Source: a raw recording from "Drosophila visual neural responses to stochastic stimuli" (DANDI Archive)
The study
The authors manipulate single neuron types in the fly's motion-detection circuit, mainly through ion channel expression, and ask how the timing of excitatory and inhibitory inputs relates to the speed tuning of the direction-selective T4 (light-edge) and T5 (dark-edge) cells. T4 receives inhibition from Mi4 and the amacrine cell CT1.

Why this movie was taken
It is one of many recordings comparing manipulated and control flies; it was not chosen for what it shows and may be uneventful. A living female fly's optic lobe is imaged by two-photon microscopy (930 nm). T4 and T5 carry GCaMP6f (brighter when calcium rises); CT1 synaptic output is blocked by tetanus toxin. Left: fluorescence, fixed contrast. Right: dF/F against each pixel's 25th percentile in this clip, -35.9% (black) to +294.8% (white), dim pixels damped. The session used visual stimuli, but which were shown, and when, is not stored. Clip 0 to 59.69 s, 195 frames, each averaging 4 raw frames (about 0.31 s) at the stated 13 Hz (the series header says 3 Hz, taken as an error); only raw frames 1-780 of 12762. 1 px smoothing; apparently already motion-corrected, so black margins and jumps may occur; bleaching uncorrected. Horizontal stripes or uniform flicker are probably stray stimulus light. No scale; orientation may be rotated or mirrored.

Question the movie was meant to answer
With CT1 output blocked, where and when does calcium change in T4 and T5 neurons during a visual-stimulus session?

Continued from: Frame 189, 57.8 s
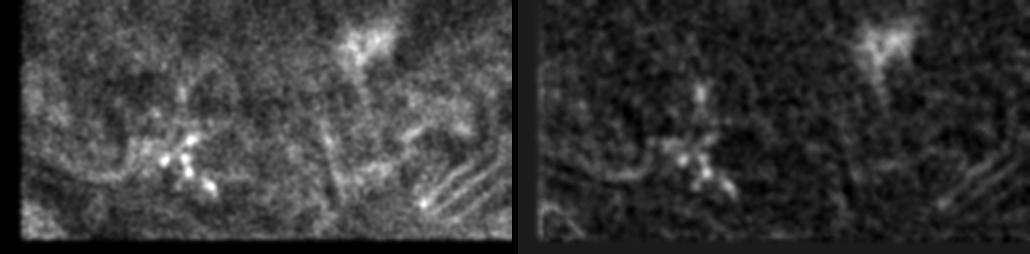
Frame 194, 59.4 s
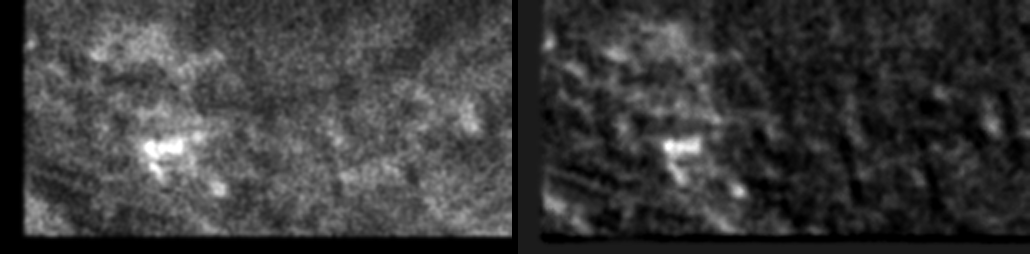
T4/T5 calcium drains from the fainter-band patch over about a second and a half, while the main-band puncta stay active and a new group lights up beside them. The patch weakens steadily in place from 57.8 s, still has about half its signal at 58.8 s and is nearly gone by 59.4 s. This gradual fall fits calcium clearance and GCaMP6f decay.

The puncta chain keeps its strength until 58.5 s and then declines slowly, with several puncta still raised at 59.4 s. The curved neurite leading to it stays lit until 58.8 s and then fades, so neurite and puncta probably belong to the same active cell or cells. The picture slips sideways from 58.2 s, but these signals hold their places in the tissue when the slip is allowed for.

At 59.1 s a compact group beside the chain begins to strengthen, and at 59.4 s it brightens sharply to nearly three times its baseline. A patch across the dim strip in the fainter band more than doubles at the same moment, which favours calcium entry and perhaps a shared drive to both bands. With CT1 output blocked, activity is still local, but its size, duration and tuning need controls and stimulus timing.

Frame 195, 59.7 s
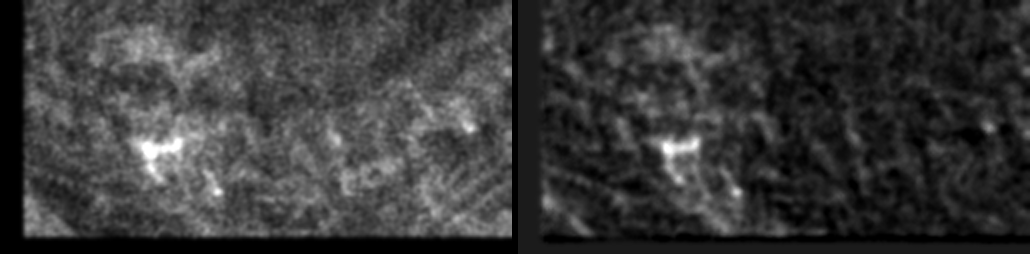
The T4/T5 group that lit up in the main band stays active as the clip ends, so its rise was not a single-frame flicker. It remains strong in raw fluorescence and dF/F at essentially the same place and level. Its outline is now more branched, with two foci joined by a thin bridge and a short tail, probably neighbouring boutons or branches and a connecting neurite. The puncta beside it are still raised but continue to decline.

Across the dim strip, the fainter-band patch that rose at the same time also persists, at a little over half the relative rise of the main-band group. It looks weaker in dF/F than it is because the picture is still displaced sideways and part of it lies over brighter baseline. Joint activity in both bands over two frames supports a shared drive, or branches of the same cells, although neither can be chosen here.

The recording shown stops before this signal decays, so its duration with CT1 output blocked is unknown.

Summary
T4 and T5 compare light signals from neighbouring columns to detect moving light and dark edges, and GCaMP6f reports their calcium. CT1 normally adds inhibition, but tetanus toxin should block its output here. The arbors began near rest (0.0 s). Changes at 3.1 s were mostly a sideways shift of the picture, and the first convincing calcium rise was a fainter-band patch at about 10.5 s, followed by a much stronger main-band cluster at 11.4 s. Neighbouring groups then rose and fell at staggered times until about 13.5 s.

Further local episodes followed: small foci at 14.5 to 16.9 s, then 18.2 to 22.2 s, 23.4 to 28.9 s, 29.5 to 37.2 s, 40.0 to 43.1 s, 49.8 to 55.7 s and 56.0 s to the end. A main-band group was still active at 59.7 s. Most signals subsided within one to three seconds, with quiet stretches between, notably about 43.7 to 49.5 s. Calcium clearance and GCaMP6f decay probably explain most of the declines. The picture repeatedly slid sideways, largely in step with its alignment margins. This created paired texture and made neurites that are bright at rest seem to appear, but most local events remained when the slide was removed.

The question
The movie answers this partly. It shows where and when calcium probably rises: in small groups of arbors in both bands, and at times in the neurites joining them, in separate brief episodes. Clear cases are 10.5, 11.4, 25.8, 33.8, 41.5, 53.5, 56.0, 57.8 and 59.4 to 59.7 s, when sites brighten in place. The frame at 3.1 s is dominated by displacement and is weak evidence. The whole field was also brighter, by up to a quarter, between about 9 and 23 s; stray stimulus light and diffuse calcium cannot be told apart.

The movie does not separate T4 from T5, identify layers, or link events to stimuli. Strong, sustained, widespread activity is not seen, although dF/F could hide a raised baseline. A genetic-control fly of the same dataset also shows sparse local events. Their median width at half height was about 0.6 s, against 1.2 s here, but two other CT1-blocked flies gave 0.6 and 0.9 s. With one dimmer control and unknown stimuli, no effect of blocking CT1 on amplitude, duration or speed tuning can be judged.

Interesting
1. Adjacent groups became active in sequence, running inward from the field's edge at 24.0 to 24.6 s and in the fainter band at 11.7 to 13.2 s, with a less simple order in the main band at 11.4 to 12.9 s. Moving edges may have driven successive columns. Confidence is moderate to high for the order, which survives realignment, and low for its cause. Map receptive fields and repeat edges in known directions, with volumetric imaging.

2. Sites in both bands became active together, joined by a strand (41.5, 56.3 s), while the fainter band also acted alone (57.5 s). This could reflect neurites of shared cells or co-driven columns. Confidence is high for the co-activity and low for its anatomy. Label single cells, or T4 and T5 separately, and use layer markers.

3. The same chain of puncta lit up three times (34.2, 41.5, 57.8 s), the last two with a thin neurite leading to it. One arbor and its neurite may have been driven repeatedly by a recurring stimulus. Confidence is high for the recurrence and moderate for a single cell. Recover the stimulus log, and trace the neurite by sparse labelling.

